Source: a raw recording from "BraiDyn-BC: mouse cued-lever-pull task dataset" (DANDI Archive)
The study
Wide-field calcium imaging of mouse dorsal cortex over 15 sessions in which water-restricted, head-fixed mice learn to pull a lever with the right forelimb within 1 s of a tone and hold it for water.

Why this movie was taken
One of many routine sessions, not chosen for its content; it may be uneventful. Awake female VG1-GC#52 (VGluT1-Cre::Ai162, 123 days), training day 11. GCaMP6s in excitatory neurons reports population calcium, not single cells, through intact skull. Olfactory bulbs top, visual cortex bottom, left hemisphere left. Left panel: blue-excited fluorescence, fixed contrast. Right: blue minus violet dF/F against each pixel's 25th percentile in the clip, -5.2% (black) to +25.0% (white); some blood-flow signal remains on vessels. 199 frames, 0-59.4 s, about 0.3 s each (9 raw frames averaged, so faster changes blur). Motion-corrected; no bleaching correction. No spatial scale. Tones (0.2 s): 3.9 (pull too short), 9.4, 32.1, 56.3 s (successful). Water: 10.4, 32.6, 56.5 s. Pulls start about 3.9, 10.2, 12.8, 13.7, 15.6, 19.5, 23.7, 27.4, 32.4, 37.1, 41.5, 45.5, 46.8, 48.5, 50.9, 56.3 s; licks accompany most.

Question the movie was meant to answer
How does activity across the cortex relate, if at all, to tones, pulls, licking, water and body movement?

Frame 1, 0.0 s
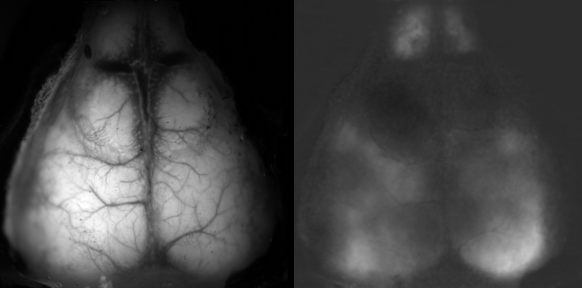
The dorsal cortex is working here as a sheet of linked areas: frontal motor fields plan and drive forelimb and tongue movements, somatosensory fields behind and lateral to them receive touch and body-position signals, and visual and retrosplenial areas lie further back. When VGluT1-lineage excitatory neurons fire, calcium enters and GCaMP6s brightens, so each patch sums many cell bodies and neurites, with a decay of roughly a second. The session asks whether tones, pulls, licks and water each engage distinct areas or one broad movement-related state. In other work on head-fixed mice, spontaneous movement and arousal account for much of cortex-wide activity, so timing alone will not separate these causes.

No tone or listed pull has occurred yet, but the cortex is not silent. Calcium is highest in posterior cortex, in and around the visual areas, more strongly on the right, and is moderately raised in parietal–somatosensory cortex on both sides, as a clear band on the left. Both olfactory bulbs are also elevated, perhaps with sniffing, although residual blood-flow signal could contribute. Left frontal motor cortex, opposite the pulling limb, sits slightly below its own reference level. The load sensor averages a little above its session mean over the first 2 s, so the animal need not be at rest; posterior activity with low motor cortex may accompany or trail an unlisted movement, and one frame cannot show which.

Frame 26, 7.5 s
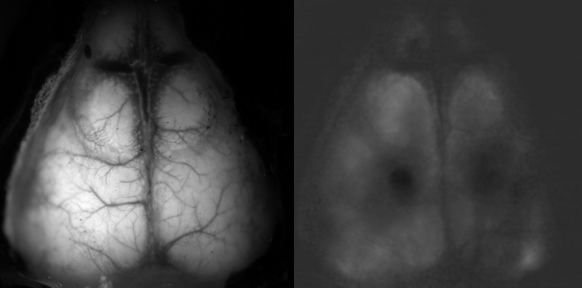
Cortical activity passes through two different states here, and only the first follows a listed event. The opening posterior activity was fading: it fell near reference by 2.4 s. After the 3.9 s tone and too-short pull, excitatory neurons in limb and trunk somatosensory–parietal cortex and visual areas were active on both sides at 5.1 s. Limb/trunk cortex was largely quiet by 6.3 s, whereas visual cortex took until about 6.9 s. A one-sided forelimb pull alone would not predict so symmetrical a pattern. Lick contacts accompanied the pull, and the load sensor averaged twice its session mean from 4 to 6 s, so feedback from whole-body movement probably contributes, plus arousal. Tone and pull nearly coincide, so their contributions cannot be separated.

By 7.5 s, calcium has shifted to frontal motor cortex in both hemispheres, more on the left, while medial limb/trunk somatosensory cortex falls below reference, most sharply on the left. No tone, pull or lick contact occurs then and the load sensor is low, so this may reflect a small facial movement or preparation rather than licking or large body movement. The dip suggests reduced firing after the earlier activity, although uncorrected blood-flow signal could deepen it.

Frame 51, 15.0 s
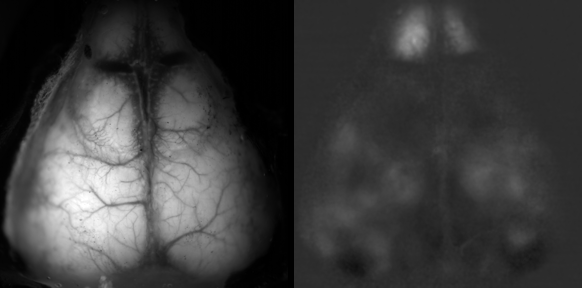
The rewarded trial moves the cortex from a quiet somatosensory state into broad sensorimotor activity. The earlier dip deepens first: by 8.7 s, before the tone, limb, trunk and lateral somatosensory cortex are well below reference on both sides. The load sensor averages only a tenth of its session mean from 8 to 10 s, so this fits low sensory feedback in a still animal, perhaps deepened by residual blood-flow signal. The 7.5 s frontal event ends by 8.4 s while left visual cortex is briefly active.

Frontal motor cortex then rises anew to about 7% at 9.0 s, just before the 9.4 s tone, so the tone did not start it. It weakens through 9.9 s, while midline retrosplenial and medial frontal neurons stay moderately active and visual cortex, especially right, is low.

The 10.2 s pull is held until 12.4 s, with lick contacts until 13.2 s, and somatosensory activity tracks that long bout: it has risen bilaterally by 10.8 s and is strongest near 13 s. Its persistence and symmetry favor licking, body movement and feedback over a right-forelimb command alone. It fades by 15.0 s despite a momentary, lick-free pull at 13.7 s, so a pull by itself does not set its size. The olfactory bulbs, at or slightly below reference until 10.8 s, climb later than cortex and peak near 14.4 s, perhaps from sniffing.

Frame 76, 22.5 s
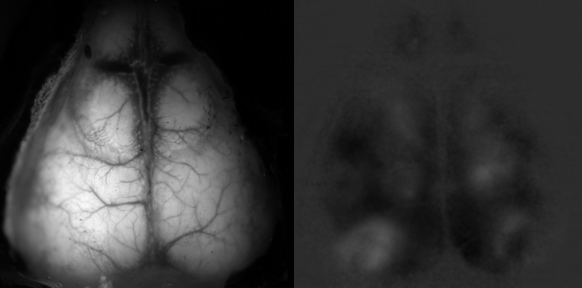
The cortex repeats a quiet-to-active cycle around two pulls made with licking but without tone or water, so neither cue nor reward is needed for the broad sensorimotor response. After the 15.6 s pull, excitatory neurons in limb/trunk somatosensory cortex are strongly active on both sides at 16.2 s, then fade. By 18.6 s these areas and visual cortex are below reference, while midline retrosplenial and medial frontal cortex are modestly raised. This resembles 9.9 s, which strengthens the case that the earlier pattern was a between-movement or preparatory state rather than a tone response.

After the 19.5 s pull, activity at 20.1 s spans frontal, somatosensory and visual areas. Limb/trunk activity keeps growing and peaks at 20.4 s, about 14% on the right against 8% on the left, so the right side exceeds its response to the previous pull. A right-forelimb pull alone would predict the opposite bias, so left-body or postural feedback probably contributes, with arousal. By 22.5 s most lateral cortex is low, with weak activity left in the right limb/trunk patch, yet left visual cortex has risen without a listed event, suggesting a separate visual or internal drive. The olfactory bulbs are near reference at 20.1 s but reach about 6% on the left by 21 s, as cortex fades, so they trail the movement state, possibly with sniffing.

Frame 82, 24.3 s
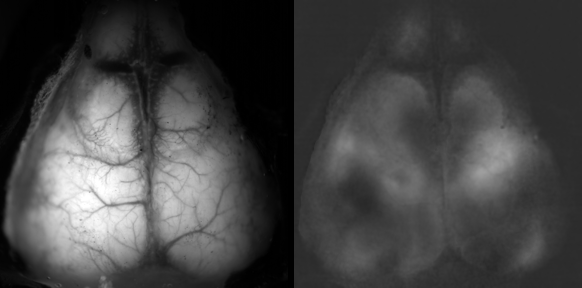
The cortex again moves from a quiet posterior and somatosensory state into broad sensorimotor activity around an uncued, unrewarded pull. The visual event starting at 22.5 s becomes bilateral by 22.8 s, when excitatory neurons in frontal motor cortex and a left lateral somatosensory patch also brighten, so it was neither purely left-sided nor purely visual. It is brief: by 23.4 s right visual cortex is far below reference, while medial frontal and midline retrosplenial cortex stay slightly raised. That repeats the pre-pull pattern of 9.9 s, and probably reflects preparation or a between-movement state.

The pull begins near 23.7 s, and by 24.0 s calcium has risen across frontal, somatosensory and visual areas, a jump too fast for blood flow alone. At 24.3 s limb/trunk cortex is strongest on the right, the same side as the pulling limb, while a left posterior-lateral patch stays low. This suggests left-body movement or postural feedback, possibly with licking, beyond the right-forelimb command. The olfactory bulbs, low at 23.4 s, recover late.

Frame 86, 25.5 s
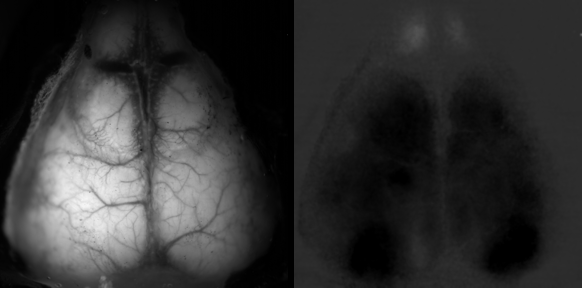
The cortex shuts down almost as a whole after the 23.7 s pull, moving from movement-related activity to a shared low state in about a second. Right limb/trunk somatosensory cortex is still strongly active at 24.6 s and is fading by 24.9 s, while the left posterior-lateral patch that had been low brightens briefly. A left lateral somatosensory patch, possibly whisker or face cortex, outlasts the rest to 25.2 s, perhaps because facial feedback continues.

By 25.5 s, 1.5 s after the last lick contact, frontal, somatosensory and especially visual excitatory neurons are far below reference on both sides. Unlike the lulls at 9.9, 18.6 and 23.4 s, frontal cortex falls too, so raised frontal activity is not a constant feature between pulls. The synchrony suggests a common loss of drive, such as stillness or lower arousal, with residual blood-flow signal probably deepening it. The olfactory bulbs peak later than cortex, at 24.9 s, and then decline too, though they are still above reference at 25.5 s. This delayed course means the low is not a uniform optical dimming.

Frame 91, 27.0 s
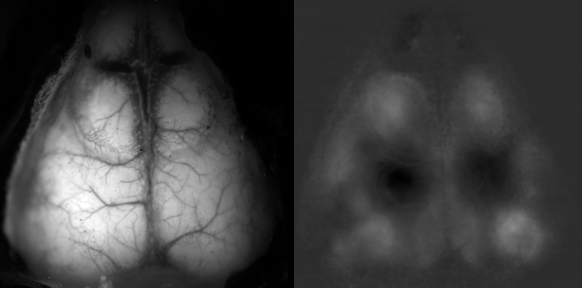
The cortex leaves its shared low state area by area, before any listed event. The low first deepens at 25.8 s. Frontal cortex starts to recover by 26.1 s, while left somatosensory and visual areas remain far below reference. By 26.4 s midline retrosplenial cortex and the lateral edge of visual cortex have jumped up on both sides. Visual activity then spreads medially by 26.7 s, and frontal motor cortex is clearly active in both hemispheres at 27.0 s. This rise is too fast for blood flow alone and suggests renewed arousal or internal drive. The load sensor is low over 26 to 28 s, which argues against large body movement but leaves a small unscored movement or visual input possible.

Limb/trunk somatosensory cortex stays low, most sharply on the left, consistent with little body feedback before the 27.4 s pull. The frontal rise may be preparatory. Visual cortex was low before the 10.2 and 23.7 s pulls but is high here, so there is no single pre-pull pattern. The olfactory bulbs sink to about reference, completing their delayed decline from the previous movement rather than responding to the new rise.

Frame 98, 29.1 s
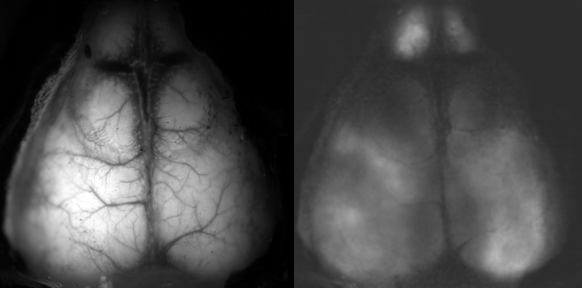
The cortex switches from a brief frontal–visual state to a movement-and-feedback state around the uncued, unrewarded 27.4 s pull, which came with licking. Frontal and visual activity is already fading at 27.3 s, so the frontal rise at 27.0 s was a short event rather than a build-up lasting into the pull, which weakens the preparatory reading. Limb/trunk somatosensory excitatory neurons climb from far below reference to clear bilateral activity by 28.2 s, with a band reaching lateral somatosensory cortex, more distinct on the left. At 28.5 s the two limb/trunk fields are nearly equal, about 12% left and 11% right, unlike the right-biased response after the 23.7 s pull. The side of the bias therefore changes from pull to pull, as expected if bilateral body movement adds to right-forelimb feedback.

By 29.1 s limb/trunk activity is fading and frontal cortex is near reference, but right visual cortex stays high and left posterior-lateral cortex rises, suggesting continuing visual input or arousal. The olfactory bulbs climb steadily from 27.6 s, a little behind limb/trunk cortex, probably with sniffing, although residual blood-flow signal, visible on vessels at 27.6 s, may contribute.

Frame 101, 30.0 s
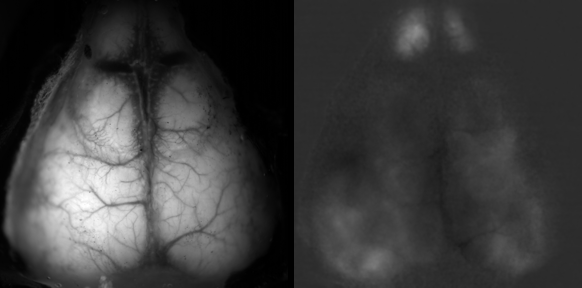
The cortex comes down from its movement-related state gradually, with no listed pull, tone or water in this interval. Pulling and lick contacts had ended by 27.8 s, yet the load sensor averages nearly twice its session mean from 28 to 30 s, so body movement probably outlasted the pull and prolonged the response. Excitatory neurons in limb/trunk somatosensory and visual cortex lose calcium signal on both sides from 29.1 to 30.0 s. A decline over about a second could largely be GCaMP6s decay after firing drops. Unlike the shutdown at 25.5 s, most areas settle near reference rather than far below it, so the end of a movement episode does not always bring a deep, shared low.

The areas do not fade equally. Lateral frontal cortex dips slightly at 29.4 s, more on the left, and is back near reference by 30.0 s, whereas left lateral somatosensory cortex ends below reference. Weak activity remains in right limb/trunk and left posterior-lateral and visual cortex, so any drive sustaining right visual cortex at 29.1 s was short-lived. The olfactory bulbs peak at 29.4 s and dim last, again trailing cortex.

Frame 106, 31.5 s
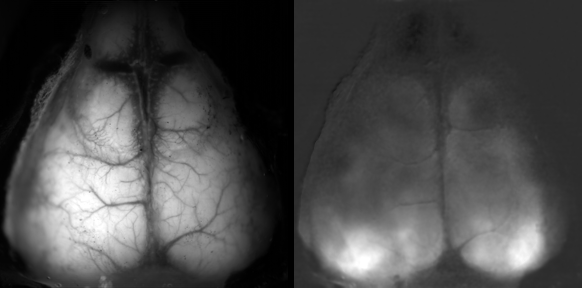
Visual cortex switches on strongly in both hemispheres, with no listed tone, pull, lick or water. Until 30.9 s the cortex stays near reference, with weak activity in posterior visual patches and left somatosensory–parietal cortex slightly low. Excitatory activity then rises broadly by 31.2 s, and by 31.5 s visual cortex is intensely active, over 20% above reference, especially laterally, while frontal and limb/trunk cortex are only modestly raised.

This surge precedes the 32.1 s tone, so the tone cannot have caused it. The load sensor averages only a tenth of its session mean from 30 to 32 s, so gross body movement is an unlikely cause too. It resembles the visual-led recovery at 26.4 s, which also came with little body movement, and probably reflects arousal, internal drive or visual input; an eye or face movement too small for the sensor is possible. Faint edges along the skull hint at slight residual motion, but the visual jump is too fast, large and localized for motion or blood flow alone, although part of the weak cortex-wide rise may be optical.

The olfactory bulbs fall from high to slightly below reference, as their delayed response to the previous movement ends, and do not join the visual surge.

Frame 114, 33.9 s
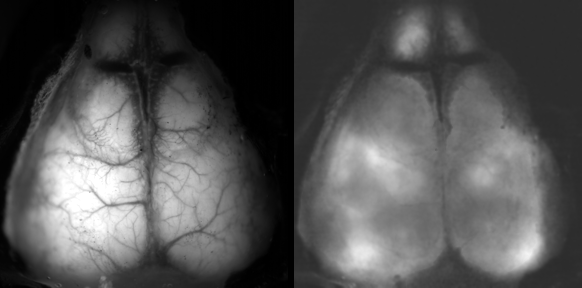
The cortex moves from a visual-led state into a sustained sensorimotor state around the second rewarded trial. Visual activity reaches its plateau by 31.8 s, before the tone, sags slightly at 32.4 s and recovers by 32.7 to 33.0 s; only then does it decline slowly, still high laterally on both sides. At 32.4 s, just after the tone and as the pull begins, no distinct new cortical patch stands out, so a separate tone response is not resolved.

The pull lasts from 32.4 to 33.4 s, with lick contacts over the same second and water at 32.6 s. Limb/trunk somatosensory excitatory neurons brighten by 32.7 s. The left side, opposite the pulling limb, leads and forms an oblique band by 33.0 s, consistent with forelimb feedback from pulling and holding the lever. More lateral left somatosensory cortex strengthens by 33.6 s, possibly with face or mouth input from licking, and a right limb/trunk patch sharpens by 33.9 s. Midline retrosplenial cortex stays comparatively low, so this is not uniform arousal. The persistence largely follows the long pull and licking bout plus GCaMP6s decay, although reward could contribute.

The olfactory bulbs rise from 32.1 to 33.9 s, becoming strongest after the pull has ended.

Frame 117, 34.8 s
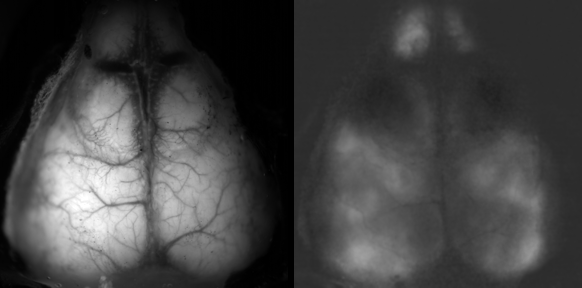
The cortex starts to leave the post-reward state from the front: motor drive seems to fall before sensory and visual activity does. At 34.2 s excitatory neurons in right limb/trunk somatosensory cortex are still active, and the patch widens laterally, so both hemispheres carry a strong sensory signal almost 2 s after the pull began, but less than 1 s after the lever was released and licking stopped. Frontal cortex then dims by 34.5 s, and its lateral parts are at or slightly below reference on both sides by 34.8 s, while a medial frontal strip stays slightly higher.

The left oblique somatosensory band, its right counterpart and lateral visual cortex weaken but remain raised, through lingering feedback, slow GCaMP6s decay or both. The lateral frontal fall comes 1.3 s after the last lick contact; after the 27.4 s pull without water it came 1.6 s after it, so reward is not required. It probably marks the end of forelimb or licking output, delayed by GCaMP6s decay. Residual blood-flow signal may deepen the dip.

Retrosplenial cortex drops close to reference. The olfactory bulbs dim from their 33.9 to 34.2 s peak but remain raised, as cortex does.

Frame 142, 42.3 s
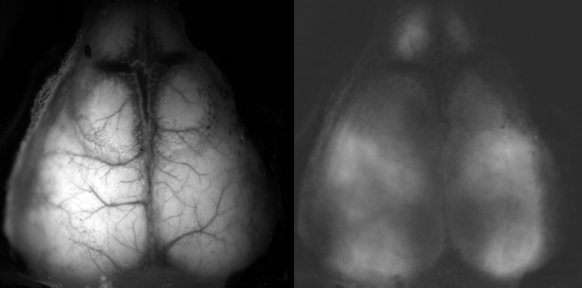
The cortex runs through two more quiet-to-active cycles around pulls made with licking but without tone or water, and limb/trunk somatosensory cortex is the area that follows them most consistently. By 36.0 s the post-reward activity has gone. Limb/trunk excitatory neurons show only a 1 to 3% flicker before the first pull; their clear rise is under way on both sides at 37.2 s, just after the pull starts, while visual cortex is slightly below reference, so a movement beginning earlier is not established. They peak at 38.1 s, more strongly on the right, and remain strongly active at 38.4 s with little frontal signal.

At 39.9 s most areas are quiet, but right lateral visual cortex stays active, probably through visual or internal drive, since the load sensor is low. Before the second pull, at 41.1 s, visual, right lateral somatosensory and, weakly, frontal cortex are raised around low limb/trunk patches. Those patches fill in by 42.3 s, as expected if movement feedback drives them. Visual cortex again differs before the two pulls.

The olfactory bulbs are high at 38.4 and 42.3 s and low between, so they rise with each movement, slightly after cortex, perhaps through sniffing.

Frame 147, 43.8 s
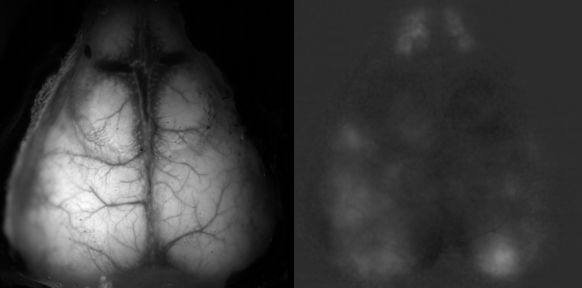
The cortex leaves its movement state in a front-to-back order, with no listed event. Excitatory neurons in frontal cortex lose signal first, near reference by 42.9 s, and lateral frontal cortex dips slightly below it on both sides by 43.5 s. This comes 1.0 to 1.6 s after the last lick contact at 41.9 s, as it has after earlier lick-and-pull bouts with or without water, which strengthens the idea that it marks the end of motor output, although residual blood-flow signal may deepen it.

Limb/trunk somatosensory cortex fades more slowly, slightly faster on the right, and is near reference by 43.8 s, consistent with waning body feedback plus GCaMP6s decay. A left lateral somatosensory patch, possibly face or whisker cortex, outlasts it, as after the 23.7 s pull.

Right visual activity shrinks to a compact patch that brightens slightly at 43.8 s. Decay alone cannot explain that, so local firing has probably resumed, through visual or internal drive. The olfactory bulbs stay high until 43.5 s, outlasting most cortical activity, then dim.

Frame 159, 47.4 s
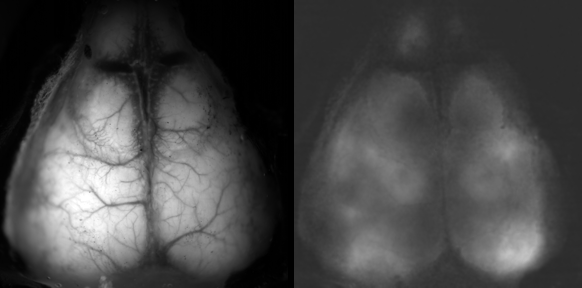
The cortex handles two closely spaced pulls, neither following a tone or water, very differently. Posterior cortex falls below reference by 44.4 s except for the right visual patch, which then fades. At 45.0 s, before the first pull, frontal motor and lateral somatosensory excitatory neurons are weakly active in both hemispheres. No lick contact is recorded then, so whisking or another facial movement is more likely than licking, with forelimb preparation possible. Frontal activity is more anterolateral by 45.6 s, as the pull starts, yet at 46.2 s frontal cortex falls back toward reference and limb/trunk cortex is barely raised. This pull was momentary and made without lick contact, like the 13.7 s pull that did not sustain the response, so a lever movement alone appears insufficient to engage limb/trunk cortex broadly.

The second pull lasts half a second and comes with licking. Visual cortex begins to rise at 46.5 s, just before it, and the rise is broad by 47.1 s. By 47.4 s paired limb/trunk and lateral somatosensory patches have joined, with right visual cortex brightest and medial frontal cortex comparatively low. This suggests larger body movement with feedback and arousal, although sharp midline and skull edges suggest motion or blood flow adds to the diffuse part. The olfactory bulbs are low during the frontal event and only partly recover by 47.4 s.

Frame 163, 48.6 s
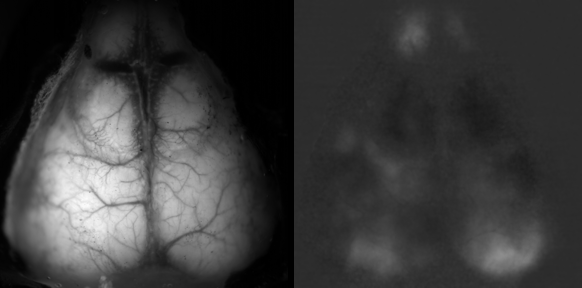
The cortex leaves its broad movement state front first, and the next pull starts while motor cortex is still low. Right lateral somatosensory and right visual excitatory neurons stay strongly active to 47.7 s. Frontal signal dims by 48.0 s and is at or slightly below reference on both sides by 48.3 to 48.6 s. As in earlier bouts, this comes a little over a second after the last lick contact, at 47.2 s. It spans the momentary, lick-free 48.5 s pull, which has no visible frontal build-up, so the dip probably marks the end of the longer licking and body-movement bout rather than the end of every lever movement. A response to the new pull may be too recent to show.

Right lateral somatosensory cortex drops slightly below reference by 48.6 s, while a weak left oblique band persists opposite the pulling limb, perhaps from lingering forelimb feedback. Visual cortex fades least, especially on the right, suggesting continuing visual or internal drive. The sharp midline and skull edges vanish with the diffuse signal, so motion or blood flow probably contributed to it. The olfactory bulbs rise to 48.0 s and stay fairly high as cortex falls, again lagging it.

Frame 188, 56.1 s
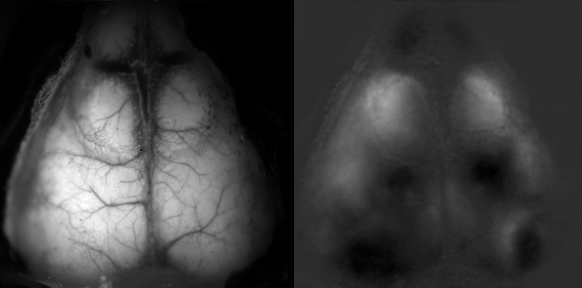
The cortex goes from a deep sensory low, through a brief broad response to the 50.9 s pull, into its strongest frontal event of this interval around the last tone. By 49.8 s, about 1.3 s after the momentary 48.5 s pull, limb/trunk somatosensory and visual cortex are far below reference, so that pull evoked no visible response. Frontal cortex rises from 50.1 s, and retrosplenial and visual cortex from about 50.7 s, all before the pull, while limb/trunk cortex stays low. With the pull and licking, somatosensory and frontal activity peaks at 51.3 to 51.6 s on both sides, and visual cortex is strongest at over 10%. By 52.2 s frontal cortex has fallen to reference, leaving a left limb/trunk patch, a left lateral patch and visual activity. At 52.8 s frontal and lateral somatosensory cortex are well below reference together, another shared low, and somatosensory cortex is still low at 53.7 and 54.9 s.

Frontal and left lateral somatosensory neurons begin to rise by 55.8 s, before the 56.3 s tone, and at 56.1 s both areas are active on both sides, in a pattern like 45.0 s but far stronger. The onset suggests facial movement or preparation of a pull that happened to coincide with the tone, although tone and pull onset may add to the last frame. The olfactory bulbs are low at 51.0 and 56.1 s, again during frontal activity.

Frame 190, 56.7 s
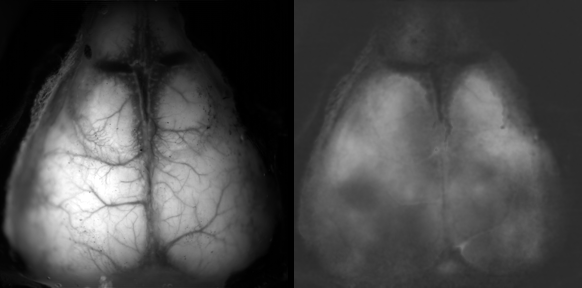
The cortex spreads from a frontal-led state into a broad sensorimotor one as the last tone and pull arrive together and water follows. By 56.4 s the deep limb/trunk and visual lows have largely filled in, and midline retrosplenial cortex is briefly raised. Sharp sinus and skull edges suggest that motion or blood flow contributes to this diffuse rise. The retrosplenial rise could reflect arousal by the tone, but a similar one at 51.0 s had no tone.

By 56.7 s the retrosplenial signal fades, while anterior-lateral somatosensory excitatory neurons brighten on both sides, probably through forelimb and mouth feedback from pulling and licking. Small paired medial limb/trunk patches emerge, suggesting body movement is joining. A left posterior-lateral patch stays comparatively low, so the activity is not uniform. Frontal cortex remains active but less focal, as if movement output continues; water at 56.5 s cannot have started that activity. The olfactory bulbs recover slightly.

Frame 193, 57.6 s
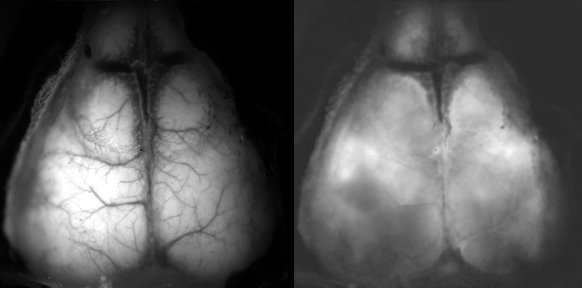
The cortex shifts from frontal-led output toward a sensory-dominated state during the last rewarded pull, first pausing and then surging. Frontal motor signal weakens slightly between 56.7 and 57.3 s, while excitatory neurons in left lateral somatosensory cortex sharpen into a compact patch and paired limb/trunk patches persist. By 57.6 s activity jumps on both sides to about 20%, with lateral and forelimb somatosensory cortex brightest and a left oblique limb/trunk band joining it. Lick contacts ended at 57.2 s, but the lever is still being pulled and the load sensor is high, so forelimb and body feedback are the likelier drivers; mouth movements that miss the sensor, or a delayed effect of the water about 1 s earlier, remain possible. The surge exceeds the response to any unrewarded pull, but this pull is also longer than those.

Frontal cortex rises again, most in its medial right part, so motor output probably continues. Left posterior-lateral and visual cortex lag, so the surge is not uniform, although its abrupt spread suggests motion or blood flow adds to it. The midline brightening at 57.0 s follows the sinus and its branches, so it is mainly vascular rather than retrosplenial firing. The olfactory bulbs climb throughout, even while frontal cortex fades, perhaps with sniffing.

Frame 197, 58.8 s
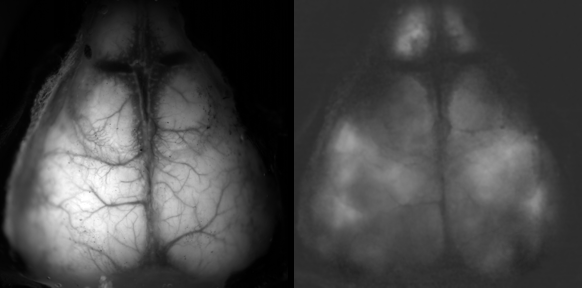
The cortex reaches its post-reward sensory peak and then winds down from the front, with no new listed pull or tone. At 57.9 s excitatory neurons in forelimb and lateral somatosensory cortex are intensely active on both sides, about 25%, with medial right frontal cortex peaking alongside. The lever is held until 58.1 s and the load sensor stays high, while lick contacts stopped at 57.2 s, so this fits limb and body feedback with continuing motor output better than licking alone. The focal peak grows even as the midline vascular edges fade, so motion or blood flow cannot explain most of it.

Lateral frontal signal falls from 58.2 s and is down to 2 to 3% by 58.8 s. That is 1.6 s after the last lick contact, as in several earlier episodes, but only 0.7 s after the lever was released. Limb/trunk and lateral somatosensory cortex dim more slowly, through lingering feedback, GCaMP6s decay or both. Far-lateral posterior patches, possibly auditory or lateral visual areas, peak on both sides at 58.2 s, later than frontal cortex, and outlast the frontal signal, so activity moves outward and back as well as declining. The olfactory bulbs peak at 58.2 to 58.5 s, especially on the left, and stay high as cortex falls, probably with continued sniffing.

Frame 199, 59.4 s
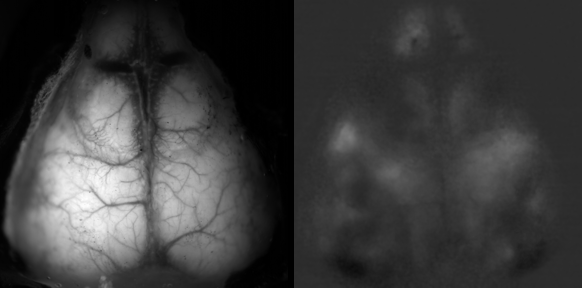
The cortex ends the clip by shedding its post-reward activity down to a small somatosensory core, with no new listed event. Excitatory neurons in the left anterior-lateral somatosensory patch, the left limb/trunk band and a broader right somatosensory patch stay raised at 59.4 s, probably through remaining mouth, whisker, limb or body feedback plus GCaMP6s decay; the load sensor stays well above its session mean over 58 to 60 s. Lateral frontal cortex returns to reference while a medial frontal strip stays weakly raised, and the posterior-lateral edge of visual cortex falls below reference on both sides, more on the left. The far-lateral posterior patches fade before this core, so the outward and backward shift I described at 58.8 s was only transient. The olfactory bulbs now drop along with cortex. Vessel outlines fade too, so blood flow may add to the diffuse decline.

Across the clip, somatosensory activity follows the load sensor's record of body movement closely, frontal and visual activity less so. Pulls with licking are followed by a limb/trunk response, whereas the three momentary pulls without lick contact are not. No separate tone or water response was resolved, and arousal remains inferred.

